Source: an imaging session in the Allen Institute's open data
# The neuron that fired after the reward it was meant to earn

A mouse was supposed to earn water by raising the activity of one neuron in its cortex. It collected 33 rewards in its first 33 trials, and only one in its last 24. That looks like a skill mastered and then abandoned, but the neuron tells a different story. In most of the early trials it did not burst until the water had already come, or did not burst at all. By the time its bursts were really needed, nothing suggests that the mouse had learned to produce them, and a few minutes later the animal went still.

The session therefore shows this patch of cortex at work with no evident learning under way. Most of its active cells follow movement, one group hands over to another when water reaches the mouth, and a small minority is most active when everything else stops.

## The circuit and the task

The mouse was a four-month-old male whose cortical neurons carried the red calcium indicator jRGECO1a. A two-photon microscope imaged one plane, 0.56 mm across, 19 times a second for 16 minutes. The protocol targets layer 2/3 of motor cortex, although the records for this day confirm neither area nor depth, and do not say how much training had gone before. The plane held 146 cells with clear activity, presumably mostly pyramidal neurons. A "burst" below means a calcium transient well above noise; single spikes were probably missed. Percentages of activity are changes in fluorescence relative to resting brightness.

Cholinergic neurons had also been given a green calcium indicator, by a virus injected at coordinates matching the basal forebrain. Their fine axons were visible among the cortical cells.

One cell, the conditioned neuron, controlled a motorised water spout. Each trial began with the spout withdrawing and a tone sounding. Whenever the cell's brightness exceeded a fixed threshold, the spout stepped towards the mouth, faster for a brighter signal. If it completed nine steps within ten seconds, a lick released water. In other mice, this task roughly doubles the conditioned neuron's activity within 40 trials, while most neighbours change little (Daie and colleagues, 2026 preprint, PMC12991118).

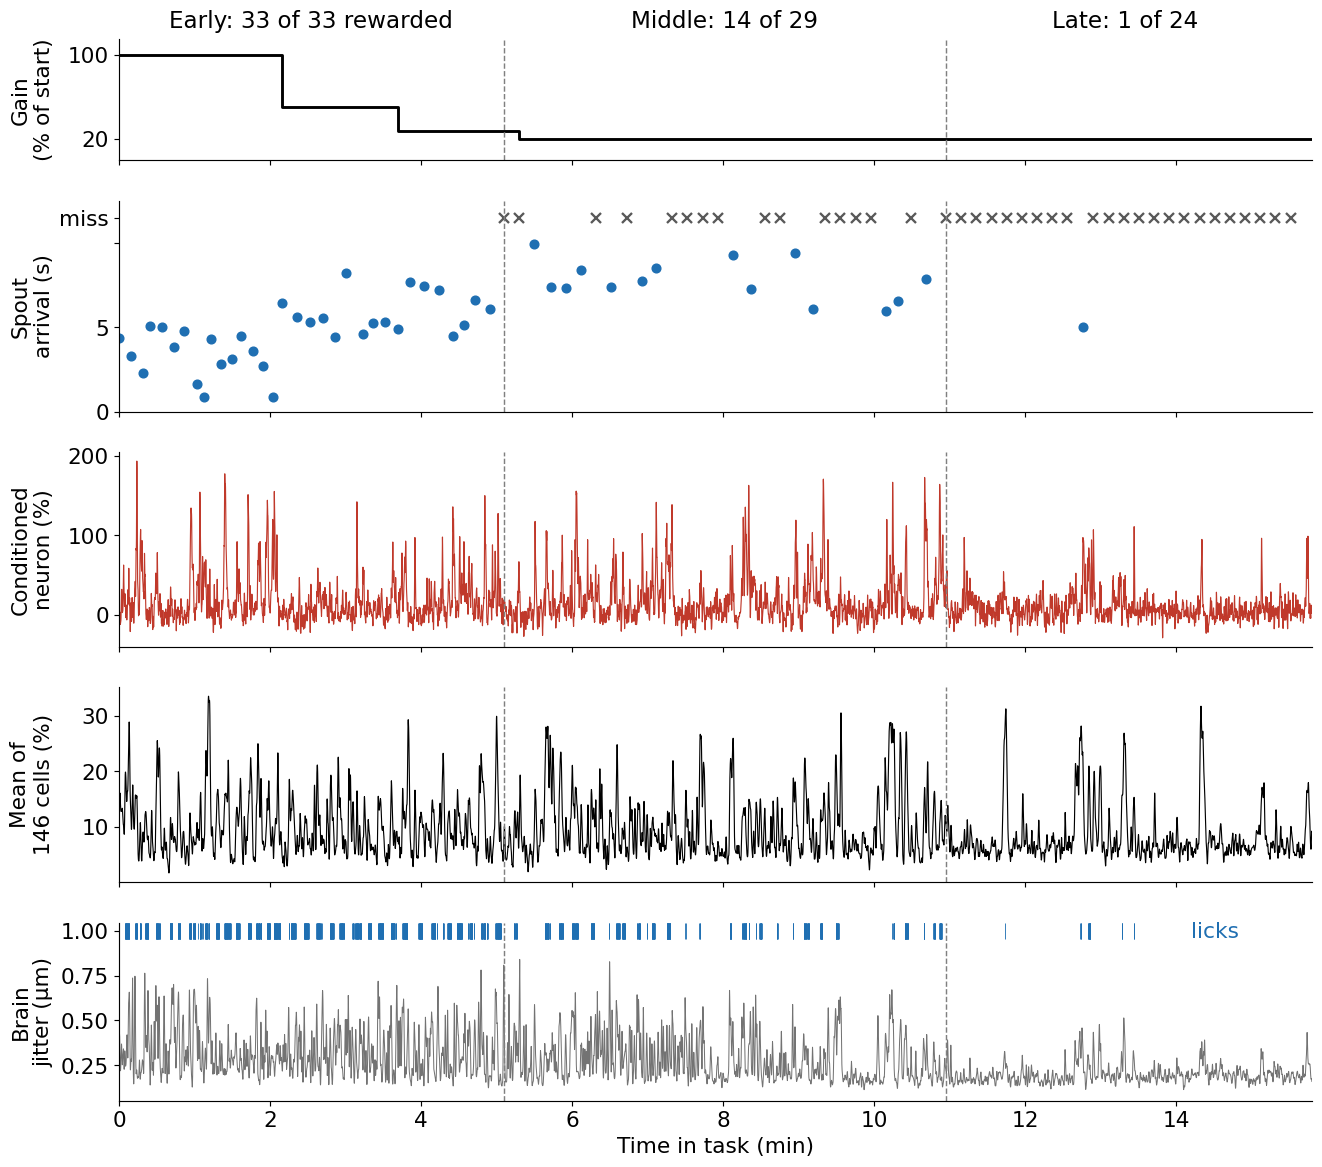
The figure shows the whole session. As the mouse kept succeeding, the experimenter cut the gain, the spout speed obtained for a given brightness, three times: to 50%, 27% and finally 20% of its starting value. Misses began around the last cut. The early, middle and late periods marked here were drawn afterwards from performance. Body movement is inferred from lick contacts and from tiny displacements of the brain, called jitter.

## The conditioned neuron

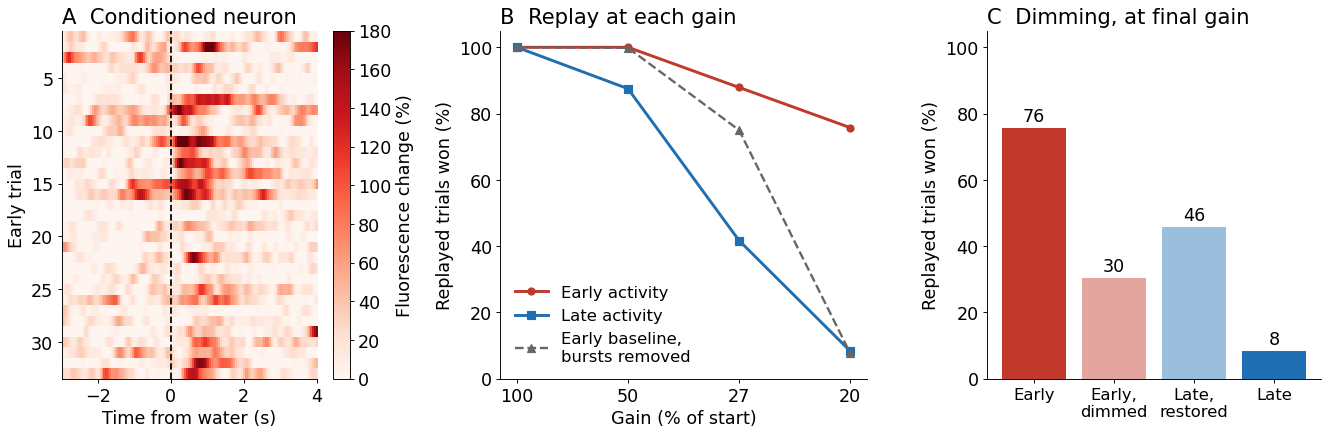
### 1. Its bursts followed water, and the early rewards did not need them

In 21 of the 33 early trials, the conditioned neuron produced no burst between the tone and the spout's arrival. It burst 5.5 times per minute while the spout approached, and 18 times per minute in the two seconds after water (panel A). Its average response peaked about 0.7 s after delivery, at 64% above resting brightness, and was among the four most reliable water responses in the field.

Tongue contact alone did not explain this. In 16 early trials the mouse licked the dry spout for at least 0.7 s before water came. The cell stood at 12% during that dry licking and 51% just after water (p < 0.001). In 11 later trials, when only an active cell could bring the spout in, the gap was smaller and not significant (39% against 64%). Licking also quickened with water, so the cell could be following taste, reward or the mouth movements of drinking.

What moved the spout, then? The threshold, which the protocol sets at the cell's median brightness before the task, lay almost exactly at its resting level, so the ordinary flicker of the measurement crossed it in 46% of burst-free frames. Its effect can be estimated by replaying the recorded signal through a model of the spout, which reproduced 84 of the 86 real outcomes and the arrival times (r = 0.96). With bursts removed, the baseline alone won every simulated trial at the starting gain, in a median of 3.7 s. The real median was 3.4 s. The baseline still won virtually all trials at half gain and 75% at the third setting, but only 8% at the last (panel B).

For the first five minutes, water thus came almost regardless of what the cell did, and a burst merely brought it about a second sooner. A circuit that learns by strengthening whatever precedes reward would have had little to work with.

### 2. The neuron showed no sign of learning, and success collapsed for three reasons

After the last cut, bursts mattered. All 15 remaining successes had a burst during the approach, against 11 of 38 misses. Yet the cell burst 8.6 times per minute in the early period and 8.5 in the middle period, and its mean activity during the approach showed no trend over those 62 trials (rank correlation 0.07, p = 0.6). Approach bursts were about half as frequent in the first 16 trials as in the following ones, but that hint of learning rests on a handful of events. In a 100-second recording before the task, the cell was already at least as active, at about 11 bursts per minute.

The experimenter's notes wonder whether the final collapse came from the harder setting or from satiety. The replay points to three contributions.

The first is gain. At the starting gain, even the feeble late activity would have won all 24 late trials.

The second is the cell's firing, which dropped to 3.6 bursts per minute in the late period. At the final gain, early activity wins 76% of replayed trials and late activity 8%. The early figure falls to 59% if only activity from before the spout's arrival is used.

The third is easy to overlook. The resting signal sent to the spout dimmed by about 8% while the threshold stayed fixed. Other monitored cells dimmed by about 6%, which points to bleaching or drifting focus, though some of the loss may be firing too weak to count as bursts. Restoring that brightness lifts late success from 8% to 46%, and imposing the dimming on early activity lowers it from 76% to 30% (panel C). Dimming may therefore have mattered about as much as reduced firing late on, although restoring brightness made no difference in the middle period. A replay cannot say how the mouse would have reacted to the extra rewards.

Fading thirst may lie behind the drop in firing. The mouse took the water all 48 times the spout arrived, but only one of those came in the late period, and its drinking had already shortened. It licked 8.5 times in the three seconds after each of the last eight rewards, against about 16 before. On misses in which the spout came within reach of the tongue, it licked in 10 of 14 middle trials and only 4 of 17 late ones. Satiety and discouragement cannot be told apart here.

## The surrounding circuit

### 3. The population rises with the first lick and barely responds to the tone

At the start of a licking bout, 84 of the 146 cells (58%) became more active and one became less active, judged against randomly shifted bout times. The count was 61 after fully subtracting the glow of the surrounding fibres, the neuropil, and 53 after discounting everything that tracked brain displacement. No more than one cell responded reliably to the start of the trial. Cue responses are common in published sessions of this task, and weak ones could have escaped detection here.

There was little sign of preparation. Across 60 bouts, population activity began to rise 0.20 s before the tongue first touched the spout (95% interval 0.14 to 0.27 s) and peaked about 0.7 s after. Brain jitter began earlier, 0.47 s before contact, so the mouse was already moving when the calcium signal rose. The indicator lags spikes, which leaves the exact order open, but no slow ramp preceded the act.

The likely explanation is that these cells carry commands for an ongoing movement, or sensory feedback from it. In 41 of 48 rewarded trials the tongue touched the spout before it had finished travelling. Contacts usually began after the sixth to eighth step, but that is also where the spout comes within reach, and any earlier licks at the air went unrecorded.

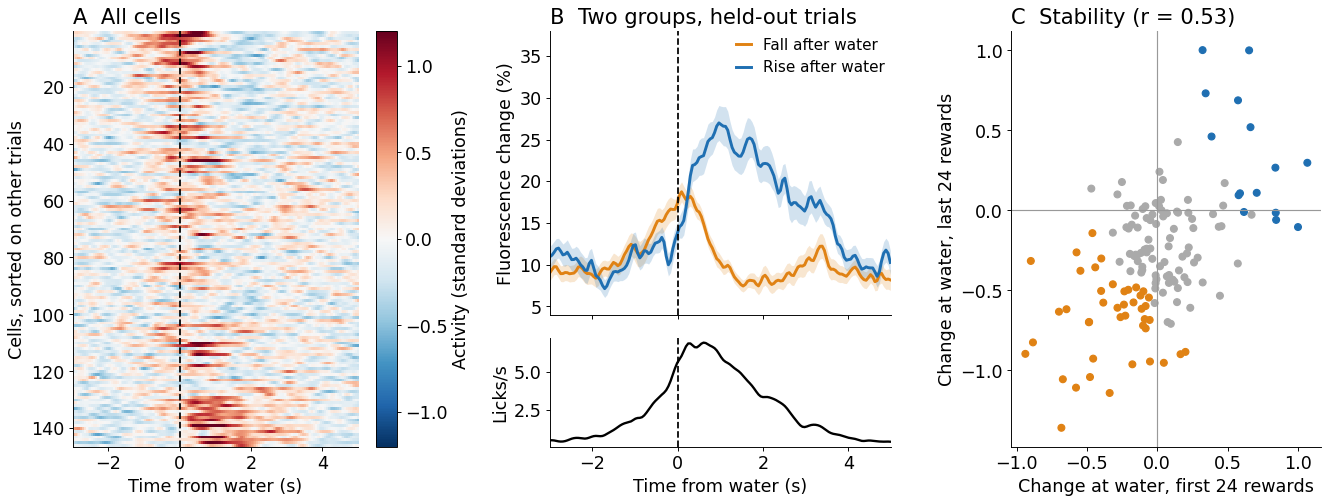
### 4. Water switches activity from one group of cells to another

Licking before water and licking after it engaged different cells. Between the moment of delivery and the period 1 to 2.5 s later, 43 cells (29%) fell in activity and 15 (10%) rose. The average lick rate in those two windows was similar, 4.4 and 4.1 per second. Stricter corrections for neuropil or displacement left about 25 falling cells and anywhere from 8 to 19 rising ones.

The pattern held in trials that were not used to choose the cells (panels A and B). The falling group climbed from 9% to 16% as the mouse licked for the approaching spout, then returned to 8% while the tongue was still working. The rising group stayed low during the approach and peaked at 27% one second after water. When water came late in a bout, the handover was delayed with it. The two kinds of cell were intermingled.

The fall is mostly a loss of excitation or a return to baseline. Only two cells dropped significantly below their level before licking, although calcium imaging is poor at showing inhibition in cells that are already quiet.

Brain jitter halved as soon as drinking began, which suggests a mechanism. Straining for a distant spout probably involves the jaw, neck and forelimbs, whereas drinking is a calm, rhythmic act. The falling group may belong to the first kind of movement and the rising group to the second. In rat medial frontal cortex, much apparent reward activity is likewise driven by consumption (PMC3622888). Nothing here demands a signal for reward value as such.

### 5. Cells largely keep their roles, but drinking responses wax and wane

Each cell's change at water during the first 24 rewards predicted its change during the last 24 (r = 0.53, panel C). Random halves of the same trials agreed better (r = 0.68; p = 0.005 for the difference). That modest drift need not lie in the cells, because dry licking before water lengthened from a median of 0.5 to 1.6 s between the halves. All 11 cells that fell significantly in the first half still fell in the second. Only 6 of 12 rising cells still rose, partly because the whole population shifted towards falling.

The rising group also changed quickly. Its activity during drinking averaged 12% over the first seven rewards, 37% over the next nine, and about 25% thereafter. The jump came when the experimenter lengthened the water valve's opening by half, on trials eight and nine, and licking during drinking also rose, from 3.5 to 5.3 per second. The later decline was not matched by any immediate drop in licking. One guess is that these cells follow a larger mouthful, or the longer drink it brings, and then adapt. This was a single change, noticed after the fact, and a small shift of focus followed it two trials later.

## When the mouse went still

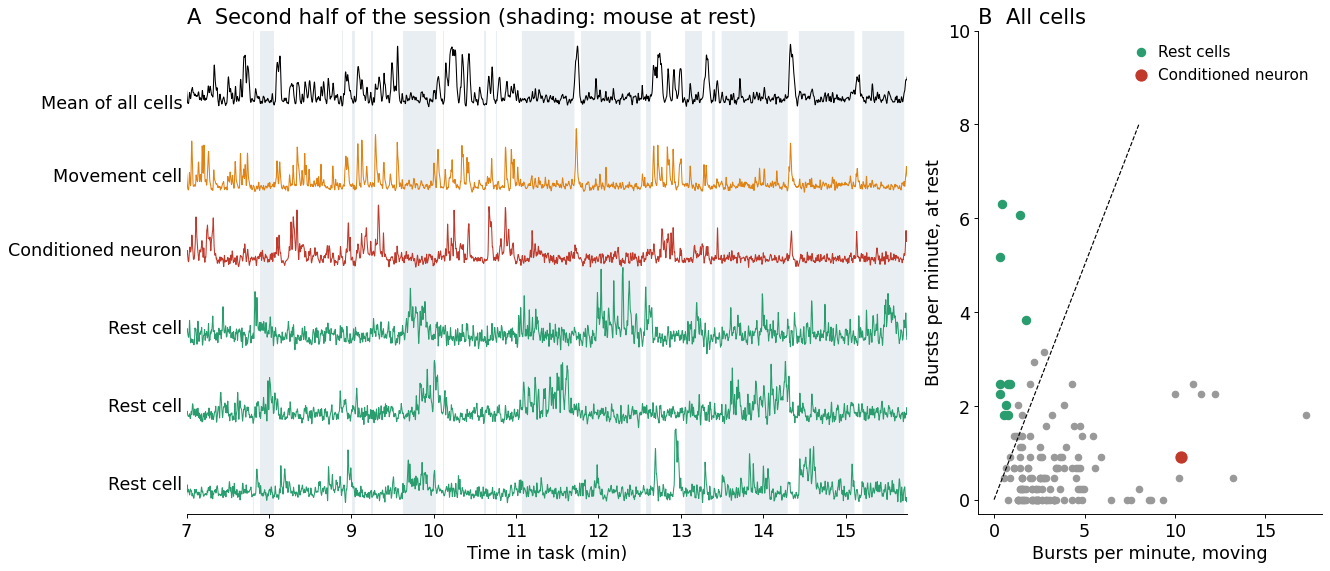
### 6. The circuit fell quiet as the animal stopped moving

The mouse moved during 68% of the early period, 40% of the middle period and 7% of the late period. The average cell's burst rate fell from 2.8 to 1.5 per minute. Across the session, 99 of 146 cells burst significantly more during movement than during rest, defined as at least three seconds without movement. The conditioned neuron was a strong example, with 10.3 bursts per minute in movement and 0.9 at rest (panel B). Activity could be driving movement or following it, or both could follow arousal.

The cells had not lost their ability to respond. In the few late movements, totalling 35 s, the conditioned neuron burst 15 or more times per minute, against 9 during early movement. Large population surges also continued at about one per minute: five early, six in the middle and four late. They lasted a median of 3.4 s and drew bursts from roughly half the cells, and the pattern across cells was similar early and late (r = 0.53). The late surges came with some jitter, no water and at most three lick contacts. Whole-body shifts or grooming are plausible causes.

This suggests a loop that sustains failure. A lower gain brings fewer rewards, the mouse moves less, a movement-linked neuron fires less, and rewards become rarer still. Misses did begin about six minutes before the lasting stillness. But the neuron held its rate through the middle period, when movement was already declining, so the loop remains a guess.

After most surges the neuropil dipped below baseline, by 4% on average for the last nine. That resembles a wave of inhibition, but cell bodies showed no dip relative to their surroundings, and apparently inert fluorescent specks dimmed at about the same time. Dilating blood vessels, known to darken two-photon images (PMC12119086), are at least as likely an explanation.

### 7. A few cells are active mainly at rest

Eleven cells (8%) ran against the population, bursting more than twice as often at rest as in movement. They were nearly silent while the mouse was winning, at 0.7 bursts per minute, and reached 2.9 in the late period. Cells picked this way from alternate stretches of the recording kept the preference in the remaining stretches, with 2.1 to 3.9 bursts per minute at rest against 0.6 to 1.3 in movement. Rest was confined to the second half of the session, but the preference held within that half alone.

They did not switch on as a group. The clearest examples fired in episodes lasting tens of seconds, which only partly overlapped (panel A). During rest, the typical correlation between two of them was zero. A shared change of focus would not easily produce such independent episodes.

The evidence has limits. Only seven cells passed an individual test, where about four would by chance. Cells chosen from the middle period alone did not significantly prefer rest in the late period, which held very little movement for comparison. The three clearest examples also lack the ring shape of a cell body in focus, and could be dendrites or the edges of cells.

In deeper layers of motor cortex, some neurons fire less during movement because the large, slow voltage fluctuations of quiet wakefulness disappear (Schiemann and colleagues, 2015, PMC4451462). The same could apply here, as could inhibition recruited by movement. Neither alone explains why the cells fire independently.

### 8. Cholinergic axons join in at the start of licking

The green signal was faint and usable only as an average over many events. In 31 small patches that appeared to contain cholinergic axons, it rose by 13% (standard error 2%) at the start of licking bouts. The rise appeared separately in both halves of the field, was absent from the inert specks and was far too large to be leakage from the red indicator. About 9% remained after discounting brain displacement, and about 4% after also discounting jitter, which removes real movement signals too.

The axons also rose briefly, by roughly 10% (standard error 5%), at the onset of population surges, most of which involved licking. Both rises agree with reports that cholinergic axons in cortex track movement and arousal (PMC10238096). Water added no detectable further rise (3%, standard error 4%), though a modest one could have been missed. Whether cholinergic tone fell as the mouse gave up could not be separated from bleaching.

## What the session suggests

In this one mouse, the conditioned neuron behaved throughout as a member of a movement-linked circuit, with a particular liking for the first second of drinking. The perfect early score needed almost nothing from it, and the late failure reflected a lower gain, a dimmer signal and a motionless, perhaps sated, animal together. My guess is that the easy opening taught the mouse to wait for the spout and lick. That habit would activate this neuron about a second too late to be of use.

